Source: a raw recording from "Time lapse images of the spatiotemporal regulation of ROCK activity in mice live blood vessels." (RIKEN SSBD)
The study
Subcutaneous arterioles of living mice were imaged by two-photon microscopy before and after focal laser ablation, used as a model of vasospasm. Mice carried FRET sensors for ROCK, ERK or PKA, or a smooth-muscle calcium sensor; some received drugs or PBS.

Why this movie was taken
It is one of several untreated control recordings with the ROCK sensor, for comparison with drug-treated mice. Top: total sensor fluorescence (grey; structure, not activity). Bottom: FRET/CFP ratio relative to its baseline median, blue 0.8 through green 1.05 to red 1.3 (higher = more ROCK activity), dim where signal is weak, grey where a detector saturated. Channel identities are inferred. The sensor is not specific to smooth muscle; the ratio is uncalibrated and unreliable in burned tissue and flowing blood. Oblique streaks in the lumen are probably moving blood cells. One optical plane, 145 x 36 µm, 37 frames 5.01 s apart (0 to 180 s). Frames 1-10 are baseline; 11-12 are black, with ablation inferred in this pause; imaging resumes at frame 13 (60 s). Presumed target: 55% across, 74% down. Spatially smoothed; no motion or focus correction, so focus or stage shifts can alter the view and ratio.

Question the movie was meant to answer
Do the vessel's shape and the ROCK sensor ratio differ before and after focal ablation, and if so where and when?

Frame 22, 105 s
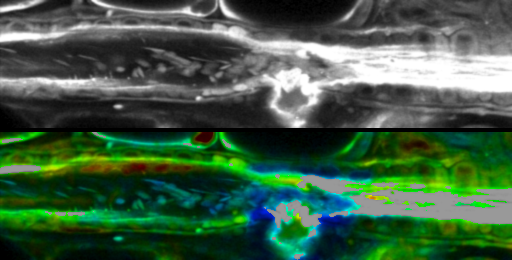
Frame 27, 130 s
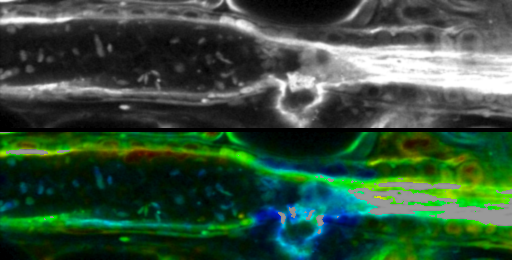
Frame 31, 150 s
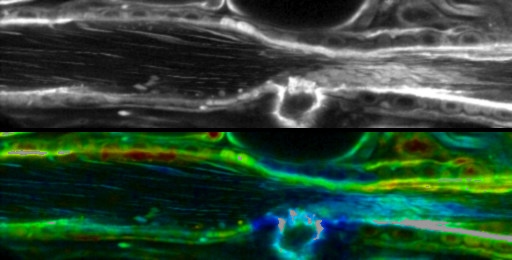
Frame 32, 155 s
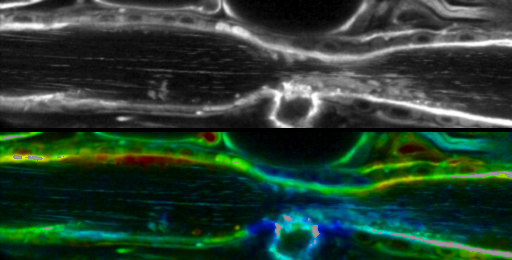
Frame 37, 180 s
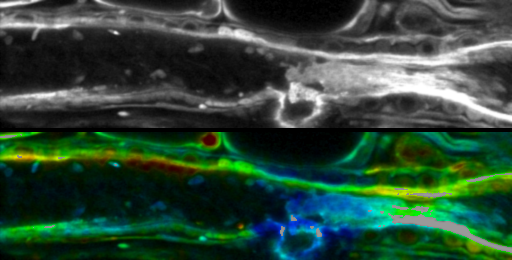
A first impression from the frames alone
Probable platelet material reads low when loose and higher when packed, in two successive cycles. Seen: loose clumps beside the wound have a very low ratio at 105-110 s, and the smooth stationary wedge at 115-145 s is moderately higher. The fresh plume and plug are very low again at 155-170 s, then shift upward by 180 s as the material packs and the right segment narrows. Known from other work: platelet ROCK supports shape change and clot contraction. Inference: the sensor may report ROCK activation as a platelet mass consolidates. Mixing with the bright lining, unequal channel backgrounds, leaked sensor and density-dependent optics could also produce the shift, and blood ratios are flagged as unreliable.

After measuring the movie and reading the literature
Clot sensor shift mostly tracks the closing wall
After laser injury of one small artery, a probable platelet plug gave a low reading on a ROCK activity sensor and appeared to rise as it packed, but the large late change is best explained by light from the closing vessel wall, and a small earlier rise has no settled cause.

The tests that would show ROCK activation could not be run: no phosphorylation-dead sensor, platelet marker, raw channels or depth stack exist here. Of the tests that could be run, several went against the claim.

When the artery is burned, a stationary clumped material fills the lumen downstream. It is probably platelets, judged only by form. The first reader saw its ROCK ratio low when loose and higher when packed, in two cycles. I confirm a measurable rise in 1 of 2. The first clumps (0.88) and the later wedge (0.88-0.90) hardly differ.

The second plug is a single event. Its interior is 0.841 at 165 s, 0.872 at 175 s and 0.882 at 180 s. From 165 to 175 s, 16 of 16 neighbouring blocks rise, and pixels of equal brightness rise too. This is not noise. Yet the lumen to the right was already narrowing, by 5-8 pixels, and the plug moved about 9 pixels between two frames. Texture did not tighten. Light gained in 6 of 9 boxes has a ratio of 0.87-1.16, which platelet and wall light together could supply; 3 of 9 boxes do not fit simple addition. The rise is largest inside the plug, which favours a change in the cells or their overlying blood. I cannot tell which.

The striking colour change at 180 s lies farther right. There the lumen narrows from 52 to 31 pixels at x=400 and brightness doubles. In 5 of 5 boxes the added light is 1.10-1.33; 3 match the upper wall, 2 exceed it. Meanwhile the plug interior changes by a median of 0.004. Wall light is the best account.

Low masses that later rise occur in 3 of 5 other movies, none free of wall overlap or changing content. One had fasudil, a ROCK inhibitor, and rose at least as much; dose and platelet exposure are unknown, and simple addition does not fit every box there either.

Processing matters. Each image is one optical plane with spatial smoothing and no focus correction, so averaging within the focal depth and smoothing across wall edges could produce the late shift. Saturated wall pixels are missing from the ratio. Ratios were read back from display colours. The paired frames are 5 s apart, so material may be exchanged unseen.

The nearest opened paper is a review describing ERK and PKA signals rising in contracting platelet aggregates; another reports cGMP in growing thrombi. A ROCK-sensor reading in a thrombus was not found, nor was the source paper.

Verdict: a low fresh plug is seen; two cycles are not confirmed; the late shift is most likely mixing; the early rise is one event of unknown cause.

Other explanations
ROCK activation in consolidating platelets. For: 16 of 16 blocks rise f34-36, rise in matched T bins, rise largest in plug rows 76-83 (+0.038 to +0.042) rather than at its edges. Against: cycle 1 flat; no texture change; similar rise in 1 of 1 fasudil movie (weak, as dose, platelet exposure and wall overlap are unknown); narrowing and movement. About 10% for the early rise, under 5% for the late shift.
Wall replacement or axial partial volume. For: ratio grades up toward walls, lumen narrowing. Against: the early rise is not greatest at the edges of the plug.
In the fasudil plug, simple addition also fails in some boxes: f35 to f36, C falls in 6 of 7 boxes while F falls less or rises; replacement or a signal change is needed.
Haemoglobin filtering as red cells leave the light path: a few per cent by my estimate from recalled spectra; not measured. About 20% for the early rise.
Other platelets entering the plane: supported by the 9 px shift; included in the 60% above.
Global drift: upper-right tissue 1.140 to 1.128, lower-right 1.019 to 1.032, lower-left 0.968 to 0.975, but upper-left wall 1.146 to 1.120 over f34-36: changes of up to 2%, mixed in sign, so not a uniform rise. Free cells in the left lumen rise 0.862 to 0.881 by one segmentation and fall 0.884 to 0.867 by another, 3-6 cells: inconclusive, cannot exclude a lumen-wide optical change.

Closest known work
Nearest opened: PMC7383902 (review, passages), reporting Hiratsuka et al. 2017 J Thromb Haemost 15:1487 (original not opened; not found by the search of): ERK is rapidly activated at the core of contracting platelet aggregates, PKA almost simultaneously, in FRET-sensor mice. Same: kinase FRET in platelet aggregates in vivo. Differs: ERK/PKA, not ROCK.
PMC4565127 (opened): cGMP FRET signal in platelets rises during arteriolar thrombus growth in vivo. Differs: messenger, mechanical injury.
PMC10877441 (opened, passages): myosin IIA drives platelet clot contraction; no in vivo ROCK ratio in the passages read.
PMC3865301 (abstract only): ROCK1-null platelets, genetics. PMC11548655 (abstract only): ROCK sensor in fibroblasts.
Left as new: only a ROCK-sensor reading within a thrombus, not found in the searches made, and here not shown to report ROCK.

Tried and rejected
Two matching cycles: rejected (1 of 2). Blue clipping: rejected as main cause. Ratio tracking pixel brightness within the plug: rejected for f34-36 (r -0.28 to -0.34) but at f37 r is +0.68, and block changes correlate with brightness change +0.65, as mixing predicts. Constant background offset: does not remove the f34-37 rise.
My own earlier statement that nearby walls stayed fixed is withdrawn: it rested on x=350, where the lower-wall search window began at the reported row; a check shows narrowing to the right. My earlier added-light range of 1.13-1.24 is also corrected: the 25-px boxes from x=360 give 1.10-1.24 across channel weights up to x=434 box start excluded, and 1.09-1.10 at x=435.
Not possible here: dead sensor, CD41 label, raw channels, z-stack, ERK/PKA movies.

